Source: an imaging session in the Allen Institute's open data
# Two kinds of running, two depths of inhibitory activity in mouse visual cortex

This mouse had a habit. After 63 of the 64 water drops it earned, it broke into a short run while it drank. At other times it ran with no reward in sight. The wheel turned at about the same speed in both cases, but the inhibitory neurons of its visual cortex told the two apart. Cells near the surface, the most faithful followers of ordinary running, gave on average no response to the drinking run. Many cells some 170 µm below them responded strongly to it.

The mouse also abandoned its task for 18 minutes, at one point sitting motionless and later sprinting, and then went back to work. Its inhibitory cells swung from their lowest sustained activity to their highest, while their responses to pictures changed little. Together these accidents suggest that inhibitory cells here carry a large signal about what the animal is doing, which differs with depth, and a small, steady visual signal on top of it.

## The circuit and the experiment

Inhibitory neurons in the cortex fall into a few families. Parvalbumin cells mainly inhibit the cell bodies of excitatory neurons, and somatostatin cells their dendrites. VIP cells mainly inhibit other inhibitory cells, and neurogliaform cells spread slow inhibition through the surrounding tissue. VIP and neurogliaform cells are commonest near the surface, and the other two families become commoner further down. In this mouse all families made the calcium indicator jGCaMP8s, so any assignment of a cell to a family is a guess.

The session followed 800 cell bodies in primary visual cortex of one adult female for 75 minutes, at about 9.5 frames per second. They lay in eight planes, each 400 µm wide. The 389 "upper cells" were 47 to 156 µm deep, roughly layer 1 and upper layer 2/3. The 411 "deep cells", imaged at the same time by a second beam, were 215 to 338 µm deep, roughly lower layer 2/3 and the border of layer 4. Activity and responses are given as percentages of a cell's baseline fluorescence (ΔF/F), after subtracting most of the glow from surrounding axons and dendrites, called neuropil.

The mouse stood head-fixed on a running disc. One of eight natural images, the set used in training, flashed for 250 ms every 750 ms, and a lick just after the image changed earned water. On 169 occasions a flash was omitted. Five minutes of grey screen came before and after the hour-long task, and a short film ended the session.

The mouse was a modest performer. In its two working periods it caught 61 of 108 changes (56%). It also tried a bout of licks about every five seconds, so that 27% of comparable unchanged flashes drew a lick.

## Running dominates near the surface, and vision grows with depth

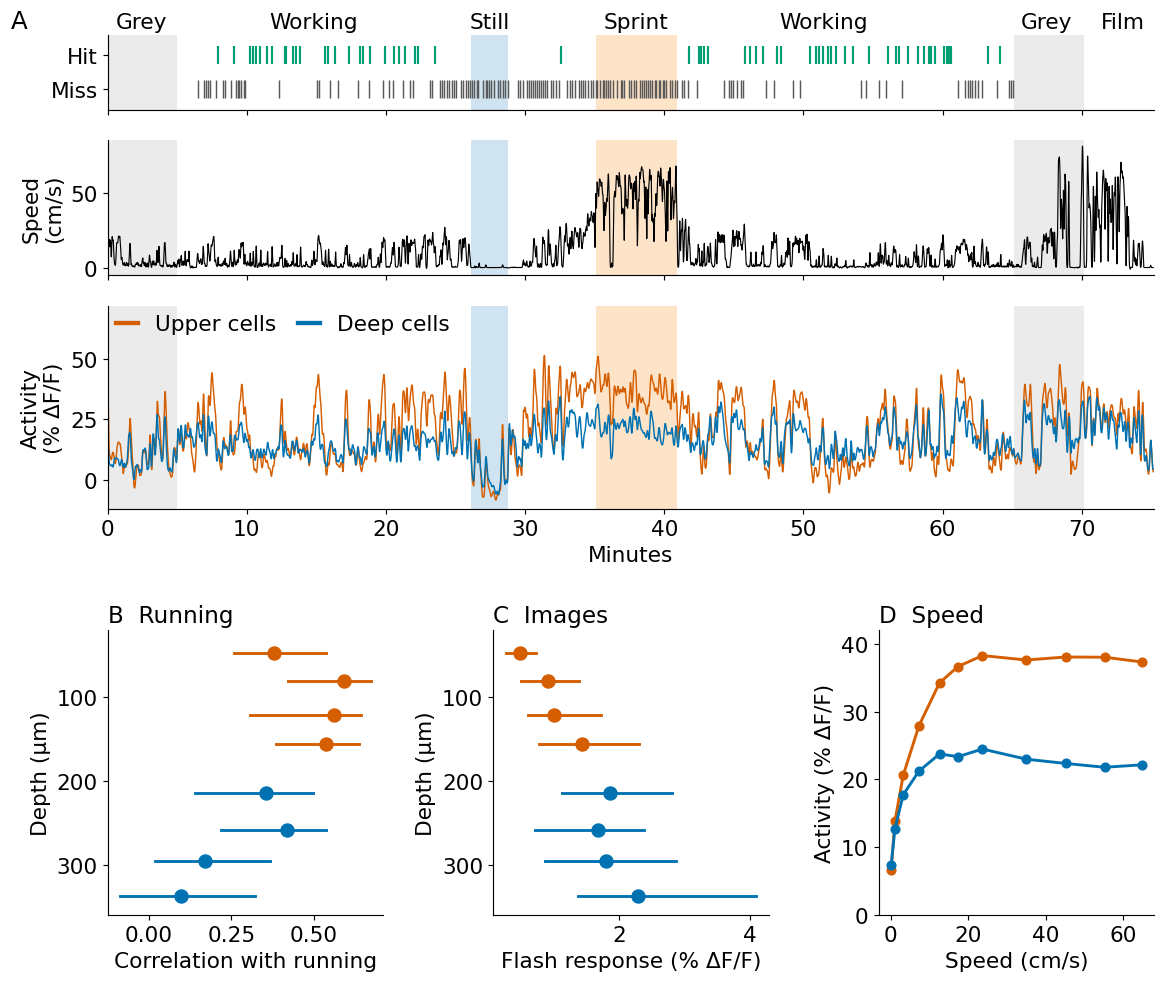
Panel A shows the whole session. Activity rose and fell with running, most of all in the upper cells, 93% of which followed running more closely than chance allows. The median correlation with running was 0.59 at 81 µm and fell to 0.10 at 338 µm (panel B; bars span the middle half of cells). The shallowest plane broke the trend, at 0.38. Running predicted 34% of a typical upper cell's variance in held-out stretches of the task, against 16% for a deep cell. The gap remained among cells with equally noisy signals and among the brightest cells. Its size is less certain, because the neuropil followed running at every depth, and with none subtracted the correlation fell only from 0.60 to 0.44.

Vision went the other way (panel C). Responses began within about 100 ms of a flash and averaged 1.1% in upper cells and 2.1% in deep cells. A single flash could be identified as one of the eight images 40% of the time from deep cells and 25% of the time from upper cells, where guessing gives 12.5%.

The running signal was far larger than this, and it levelled off early (panel D). Upper cells averaged 7% at rest, 34% at 10 to 15 cm/s, 38% at 20 to 30 cm/s and 37% above 60 cm/s, a speed reached in one long sprint. The indicator was not saturated, since a typical cell's peaks reached more than twice its sprinting level. The plateau was less flat during the final grey screen, when sprinting added 5 percentage points.

Other work offers a mechanism. Acetylcholine-releasing axons in visual cortex signal whether a mouse is running better than how fast (Yogesh and Keller, 2024, eLife). Inhibitory types with more of their axon in layer 1 are more active during arousal, and types favouring rest carry more inhibitory acetylcholine receptors (Bugeon and colleagues, 2022, Nature). The gradient here probably reflects a changing mixture of cell types under a shared, switch-like input.

## Upper cells do not follow the run that comes with drinking

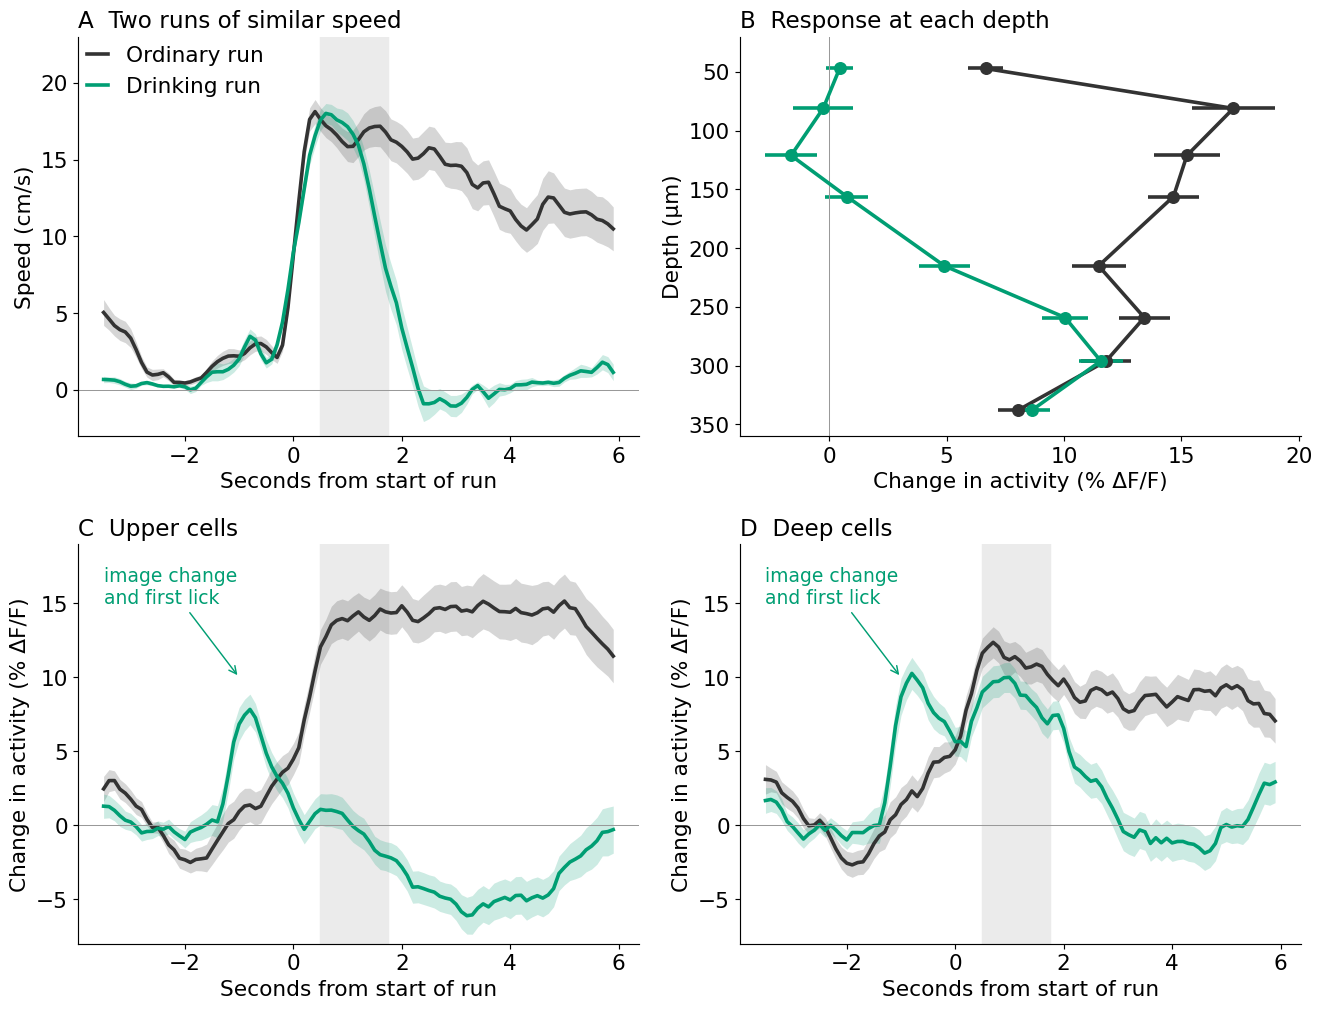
The drinking run was stereotyped. It began about 0.7 s after the reward, peaked near 20 cm/s and lasted 1.8 s. Forty-four such runs started from rest, as did 51 ordinary runs, and in the shaded window their speeds averaged 15 and 17 cm/s (panel A).

Upper cells rose by 14.0% in ordinary runs (95% interval 11.6 to 16.3). In drinking runs they changed by −0.2% (−2.2 to 1.6). They responded briefly to the image change and first lick, returned to baseline as the wheel sped up, and then sank 5% below it (panel C). Ordinary runs excited 86% of upper cells, whereas drinking runs excited 29% and suppressed 28%. Even the 142 upper cells most closely tied to running, which gained 21% in ordinary runs, gained nothing on average.

Drinking runs were shorter and started from lower activity, but neither fact explains the result. Fourteen brief ordinary runs still raised upper cells by 14%. In 23 pairs of runs matched for speed and starting activity, the responses were 19% and −2%. The contrast held in both halves of the session. It also survived complete subtraction of the neuropil. On 18 occasions the mouse was already running before the reward, and upper activity then fell from 34% to 20%, although the drinking run was still brisk.

The quiet outlasted the drink. Upper cells averaged 7% a few seconds after a reward, 15% after about 20 seconds and 27% after 40 seconds or more. Most of this recovery came with the return of ordinary running, since in still moments activity rose only from 6% to 12%.

This was unexpected, because reward activates most VIP cells across the cortex in mice learning an auditory task (Szadai and colleagues, 2022, eLife). Here the mixed upper population was already falling in the second after the water arrived, though a rewarded minority could hide in that average. My guess is that upper cells follow a restless, aroused state that usually accompanies running, and that drinking ends this state even while the legs move. But every drinking run combined an image change, water and sustained licking, and any of these could be the cause. Without pupil or video measurements, it also remains possible that the drinking run was a different gait.

## Some deep cells respond most when the mouse licks and moves

Deep cells responded to both runs, by 11% to the ordinary kind and 9% to the drinking kind (panel D). The drinking response emerged gradually with depth, from about zero at 156 µm to 5% at 215 µm and 12% at 296 µm (panel B).

The similar averages conceal different mixtures of cells. Across all 800 cells, the pattern of responses to each kind of run repeated well between the two halves of the session (correlations of 0.85 and 0.88). Yet the two patterns correlated with each other at only 0.14.

Eighty-one deep cells, one in five, rose by more than 20% during drinking runs, compared with only 10 upper cells. They were the top of a continuous range, with no gap separating them from the rest. Deep cells picked this way in the first half of the session rose by 30% in the second half, twice their response to ordinary runs. They did not need water. Unrewarded licks raised them by 18%, against 6% for other deep cells. The wheel moved during nearly all of these licks too, so the cells may follow either licking or the movements that go with it.

The 81 cells were intermingled with others, though about three-quarters lay in one half of the field. They also fluctuated together in front of the grey screen. With the effects of running and licking removed, their mean correlation there was 0.20. Random groups from the same depths averaged 0.11, and none of 1,000 exceeded 0.16.

They may share a movement-related input. It is tempting to think that they silence the upper cells, as somatostatin cells can silence VIP cells, but the session cannot decide this. Drinking runs with a larger deep response also had a larger upper response (correlation 0.52), and no reliable link remained once the fluctuation shared with other deep cells was removed.

The brain itself appears to have shifted during drinking, since cells at one edge of the field dimmed while those at the opposite edge brightened. Leaving out cells near the edges changed neither the upper nor the deep result. Movement in depth was not measured, however, and could contribute to single cells' responses.

## The cells agree on which images are strong

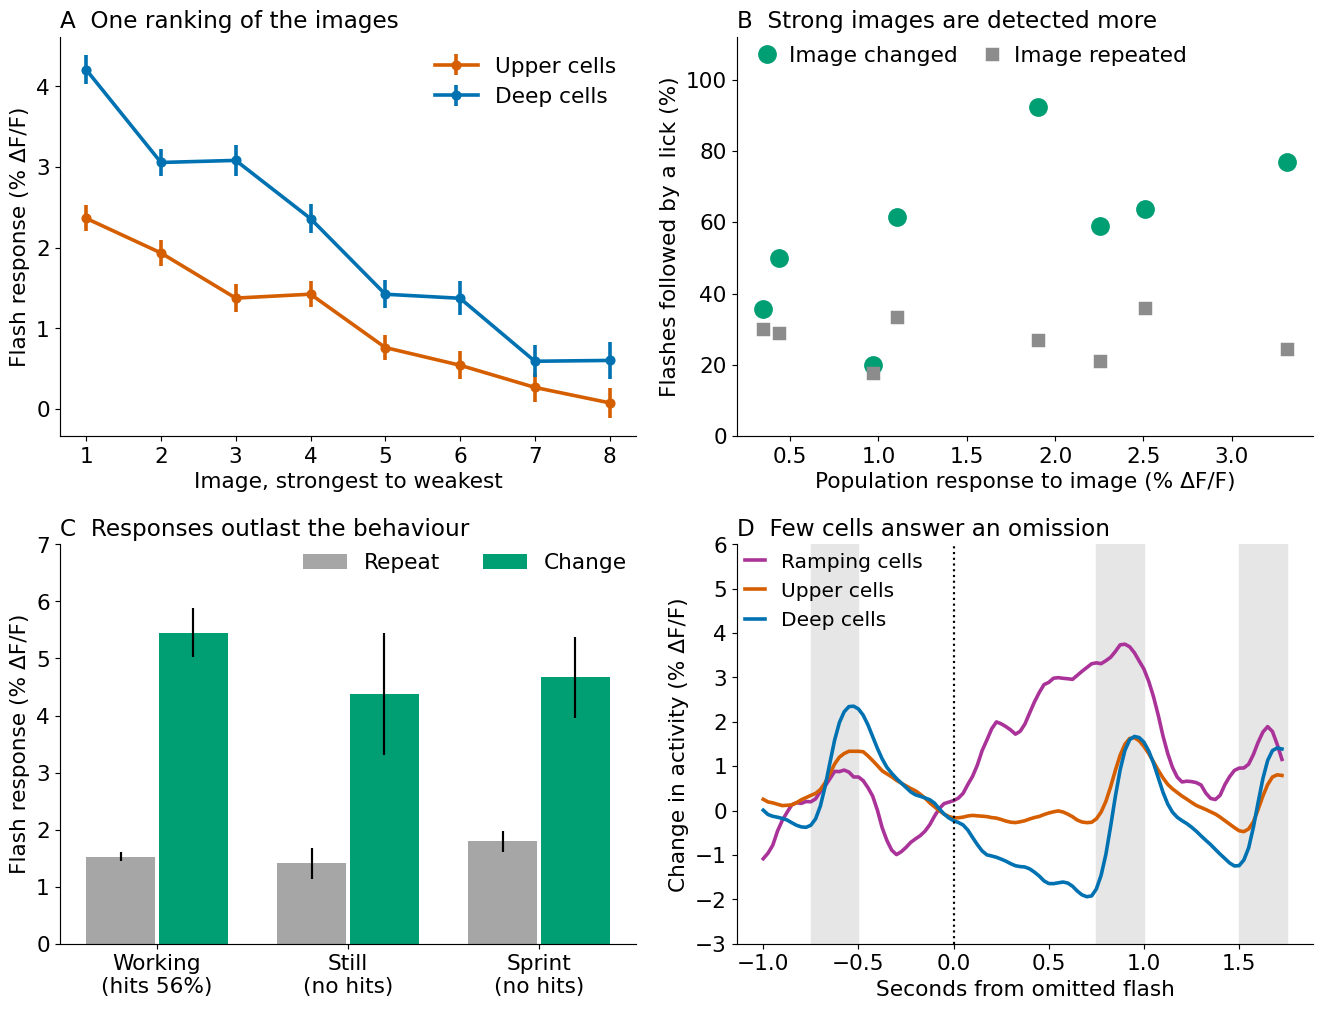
Repeated flashes excited 628 cells (79%) and suppressed only 2%. Complete neuropil subtraction lowered the excited share to 60%. The cells largely agreed about the pictures (panel A). Although the images were matched in mean brightness, the strongest drove the population about nine times as much as the weakest, 3.3% against 0.35%. The same image won at all eight depths. It was the favourite of 47% of excited cells, and 95% preferred one of the top four.

This single ranking accounted for 64% of the repeatable differences between responses to the images, or 56% after complete neuropil subtraction. It was also present in the brightest cells, which are least contaminated by their surroundings, and it persisted while the mouse was off task.

For part of the session the ranking also matched behaviour. While working, the mouse caught 39 of 54 changes to the four strong images (72%) and 22 of 54 changes to the four weak ones (41%; panel B). Strong images did not simply provoke licking, since their repeats drew licks 27% of the time against 28% for weak images. But nearly all of the advantage came before the lapse, when the mouse caught 21 of 28 strong changes and 6 of 28 weak ones. Afterwards it caught 18 of 26 and 16 of 26, although the cells' ranking had barely changed. With only eight images, the overall link is no more than suggestive (rank correlation 0.74, p = 0.04).

Many inhibitory cells are known to pool input from nearby excitatory cells with varied preferences. Their shared ranking probably measures how hard each image drives this patch of cortex, perhaps through local contrast. A mouse that licks at a sudden rise in cortical activity would show the early bias, but the session cannot show that these cells contribute to the decision.

## Visual responses persist when the mouse stops working

During its 18-minute lapse the mouse caught 1 of 96 changes. For nearly three minutes it sat almost motionless, and upper cells averaged 1%. Later it sprinted for nearly six minutes at a mean of 47 cm/s, and they averaged 37%. In both working periods they averaged 17 to 18%. The mouse missed all 15 changes while still and all 33 while sprinting.

The visual signal hardly registered these swings (panel C). Repeated flashes evoked 1.5% during work, 1.4% during stillness and 1.8% during the sprint. Changed images evoked about three times as much: 5.5%, 4.4% and 4.7%. A readout of image identity learned during work was right on 40% of held-out working flashes, 43% of still flashes and 39% of sprinting flashes. The extra response to a change therefore needs neither a lick nor engagement. It probably arises because a new image reaches inputs that repetition has not yet weakened.

There were small differences. Over the whole lapse, change responses were 19% weaker than during work, though no weaker than for changes missed during work. Within the working periods, hits evoked 2.2 percentage points more than misses of the same image. But unchanged flashes that drew a false lick showed a similar excess, 2.7 points. The excess seems to accompany the coming lick and need not mean that the mouse saw the change better.

Mice are known to perform best at intermediate arousal and to disengage at both extremes (Hulsey and colleagues, 2024, Cell Reports). The stillness and the sprint resemble those extremes, but upper-cell activity did not mark out a best middle range. During the lapse the mouse also missed all 28 changes that arrived when these cells were at intermediate levels, 5 to 30%. During work it did best when they were quietest, catching 11 of 13 changes below that range, 37 of 61 within it and 13 of 34 above it, perhaps because it missed more while running. Since the images still reached these cells during the lapse, the failure probably lay in how the rest of the brain used the signal.

## Few cells respond to a missing flash

In this task, VIP cells are known to ramp up when a familiar image is omitted (Garrett and colleagues, 2020, eLife). In this mixed population such cells were rare. Only 21 of 800 rose reliably during the gap, while 88 fell, 72 of them deep. Nearly all the falling cells were ones that flashes excite, so their fall is probably just the last response fading. On average the deep cells lost 1.7% and the upper cells stayed level (panel D, where grey bands mark flashes).

The best ramping cells, chosen on half the omissions, rose by about 3% on the other half. Ramping cells occurred at every depth and did not depend on licking. Their count ranged from about 15 to 40 with the time window used, and only four passed a test based on inferred firing events. Their climb began before the flash was due and was cut short after the next image arrived. They may be VIP cells recovering from suppression by each image, which would require no prediction of the missing flash.

## Cells keep the same partners without a stimulus

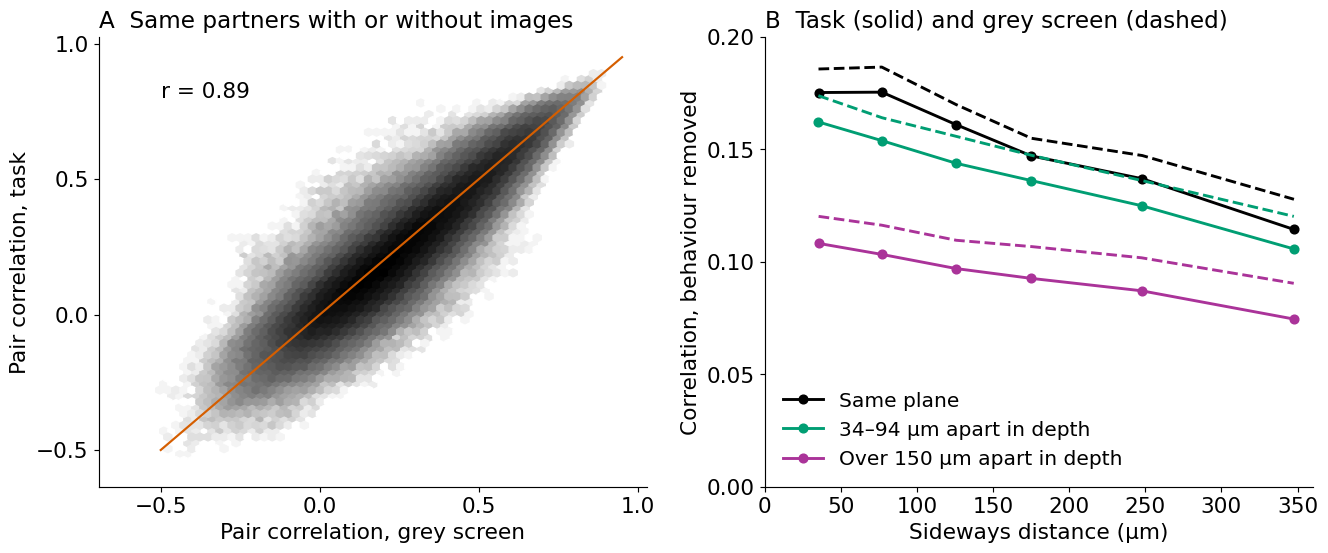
The grey screen left the population's shared activity almost unchanged. Pairs of cells correlated at 0.24 on average without images and 0.23 during the task, once average image responses were removed. In both conditions a single shared fluctuation carried 30% of the variance, and during the task it followed running closely (correlation 0.79). Upper cells were bound together more tightly than deep cells, at 0.36 against 0.16.

The same pairs were coupled in both conditions. Across all pairs, grey-screen and task correlations matched at 0.89 (panel A). The match was 0.83 with running and licking accounted for, and 0.74 after also removing the strongest remaining shared fluctuation. These finer partnerships said little about which images a pair liked beyond the common ranking (correlation 0.09). They formed overlapping groups with no sharp boundaries.

Distance mattered moderately (panel B). With behaviour accounted for, neighbours within 50 µm in one plane correlated at about 0.18, and cells over 300 µm apart at 0.11. Cells stacked above one another but more than 150 µm apart in depth also correlated at only 0.11. The sideways decline appeared between separate planes too and survived complete neuropil subtraction, so shared light is an unlikely cause. Only three pairs looked as if they might be one cell seen in two planes.

Stable partnerships of this kind probably come from common inputs and from connections within cell families, though unmeasured movements could supply some of them. The images made only a small addition to a pattern that was already there.

## What this session adds

In this one mouse, running was a good predictor of activity in superficial inhibitory cells until the animal drank. Then the prediction failed, while some cells deeper down responded twice as strongly as they did to an ordinary run. A cell that correlates with running may therefore be reporting the circumstances of the run. Whether the upper cells and these deep cells are distinct molecular types, and whether acetylcholine falls during the drinking run, are the two questions this session raises most directly.

